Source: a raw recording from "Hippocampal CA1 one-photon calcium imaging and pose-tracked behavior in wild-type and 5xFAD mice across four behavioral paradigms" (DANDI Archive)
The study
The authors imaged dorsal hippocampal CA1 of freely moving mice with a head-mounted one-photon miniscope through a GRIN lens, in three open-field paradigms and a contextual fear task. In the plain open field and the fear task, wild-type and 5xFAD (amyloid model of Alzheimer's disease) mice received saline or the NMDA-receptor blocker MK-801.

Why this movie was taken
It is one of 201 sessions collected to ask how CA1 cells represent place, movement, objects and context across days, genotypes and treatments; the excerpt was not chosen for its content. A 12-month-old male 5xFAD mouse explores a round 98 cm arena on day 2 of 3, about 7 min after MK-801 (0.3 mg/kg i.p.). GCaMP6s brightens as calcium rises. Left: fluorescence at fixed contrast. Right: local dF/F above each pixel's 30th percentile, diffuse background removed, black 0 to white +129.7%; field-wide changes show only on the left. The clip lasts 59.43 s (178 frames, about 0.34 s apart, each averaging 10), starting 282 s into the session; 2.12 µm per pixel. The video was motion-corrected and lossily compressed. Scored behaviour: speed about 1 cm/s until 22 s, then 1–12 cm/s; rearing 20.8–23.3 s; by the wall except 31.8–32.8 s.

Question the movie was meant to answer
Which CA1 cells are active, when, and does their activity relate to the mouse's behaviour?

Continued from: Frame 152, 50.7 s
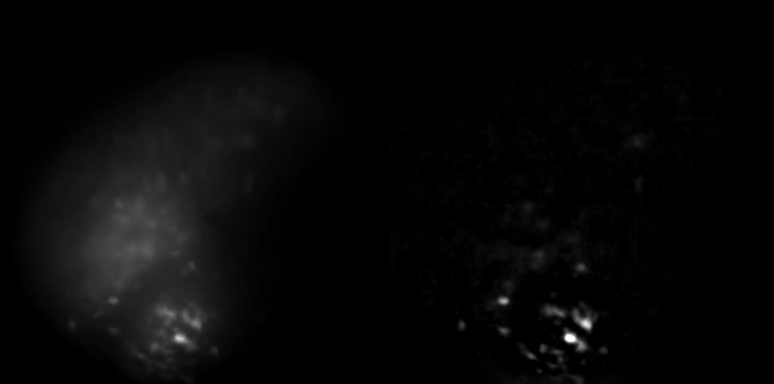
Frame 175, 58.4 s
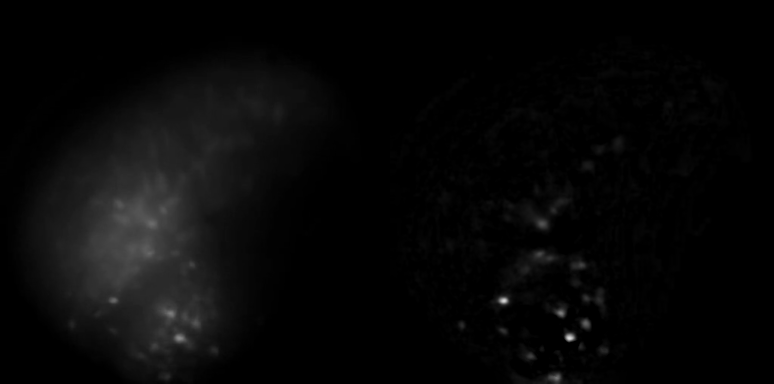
CA1 tissue that took part in the surge returns to sparse firing, one cell at a time. The merged patches lose calcium until only compact spots remain. The cell that burst at 50.7 s dims only gradually over almost 8 s, so it probably keeps firing as its calcium clears. By 58.4 s another soma-sized spot stands out within the old surge, in raw fluorescence too, so recovered excitability no longer rests on one cell. This further weakens a prolonged, spreading-depolarization-like silencing, but does not prove a seizure-like burst.

Around it, the side cell reaches the ceiling by 52.0 s and stays bright. A flank cell appears by 53.4 s and fades by 57.1 s, two lower-edge cells join by 54.4 s, and a mid-field cell stays active for seconds. Such varied timing suggests separate drive, possibly place-related during movement. The crescent of glow above the surge at 58.4 s could be neuropil, out-of-focus cells or slight shift.

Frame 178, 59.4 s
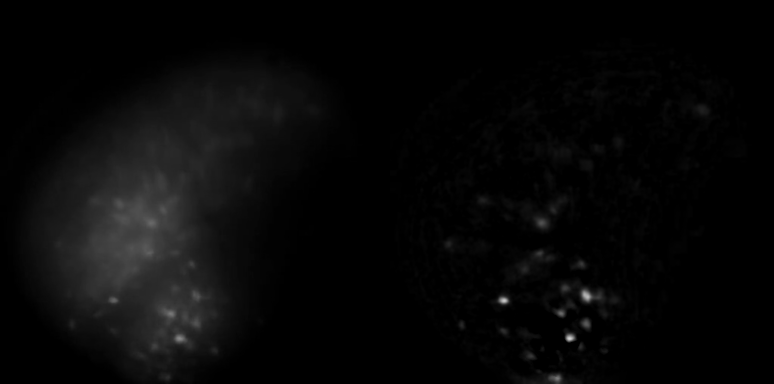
CA1 ends the clip with sparse, one-by-one recruitment, now including tissue around the late-recruited flank of the old surge. A cell there rises slightly by 58.8 s, then strongly by 59.1 s, and stays up at 59.4 s, when a fainter neighbour joins. It is compact and brighter in raw fluorescence too, which favours a fresh spike burst. Cells in this last-emptying region therefore probably can fire again about 20 s after the flank peaked, and so far the new burst has drawn in only its immediate surroundings.

Far from the surge, an upper-end cell emerges from 58.8 s and two weak mid-field cells follow. The established bright cells hold their places, so tissue shift is unlikely to explain these onsets. Separate place- or movement-related drive along the wall is plausible, but tuning needs repeated passes. One surge cannot reveal its cause. However, a day earlier, with no injection, the same mouse showed a similar surge at the same lower edge, so MK-801 is not required for this kind of event. Amyloid pathology and viral indicator expression both remain possible contributors.

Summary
CA1 pyramidal cells fire sparsely because interneurons restrain excitatory drive, and GCaMP6s reports each burst as a calcium rise lasting about a second or more. From 0 to 21 s, with the mouse nearly still, activity passed from cell to cell over seconds, and one lower-edge cell fired three times. Several neighbours brightened together around 22–23 s, as rearing ended and walking began. Scattered cells then joined stepwise, and at about 25.5 s half a dozen distant cells jumped together during faster walking.

From about 29.5 s two lower cells climbed steeply, reaching the display ceiling by 31.2 s. Surrounding cells and neuropil joined from 32 s. The surge then travelled inward at about 18 µm/s and along a flank until about 39 s, crossing a patch roughly 200 µm wide (150–235 µm by threshold). Its first-recruited margin emptied from about 35 s while the front still advanced, and summed fluorescence peaked near 37 s. The last-recruited flank stayed bright longest. Single cells within the old surge fired again from 50.0 s, and sparse firing had returned by 59.4 s. What caused the surge was not tested.

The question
Partly. The movie shows which regions and many individual cells were active and when: scattered cells at 0 s, a lower-edge pair at 31.2 s, a travelling surge at 36.9 s, its decline at 41.6 s and separate cells again at 59.4 s. Within the surge, clipping, scatter and neuropil prevent assigning signal to single cells.

The link to behaviour is not established. Turnover during near-stillness shows that firing did not require running. Co-activations at 22–23 s and 25.5 s coincided with rearing's end and with walking, but only once each. The surge began before the mouse left the wall (31.8 s) and outlasted its return. Place tuning would need repeated passes, and surge periods should be excluded from such maps.

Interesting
1. The surge was a slow, confined wave: onset swept inward at about 18 µm/s while distant cells kept turning over. Size and speed match calcium microwaves reported after viral indicator expression in CA1, 200–300 µm across at 5–25 µm/s [PMC11265795], and it is slower than hippocampal spreading depolarization in slices [PMC8663723]. The cited work used the synapsin promoter and this mouse a CAG vector, so I think a microwave is the leading candidate, with a focal seizure-like event still possible. Local field and DC recordings, and a lower viral dose, would test it.

2. MK-801 is not needed for such events. The same mouse had a similar surge at the same edge the day before without injection, and another 5xFAD mouse given MK-801 had one spanning a motionless bout. Clips from a saline 5xFAD mouse, a third MK-801 5xFAD mouse and an MK-801 wild-type mouse showed no clear onset. One minute per animal cannot give rates; counting surges in all sessions by genotype, drug and expression level would.

3. Each site stayed above half its peak for about 6 s, and later-recruited tissue mostly emptied later. Compact cells fired within the old surge by 50.0 s and near its last-emptying flank by 59.1 s, so excitability may recover within about 10–20 s. I am fairly sure of fresh bursts, less sure that these same cells joined the surge. Tracking segmented cells through repeated surges would show whether firing and place fields recover.

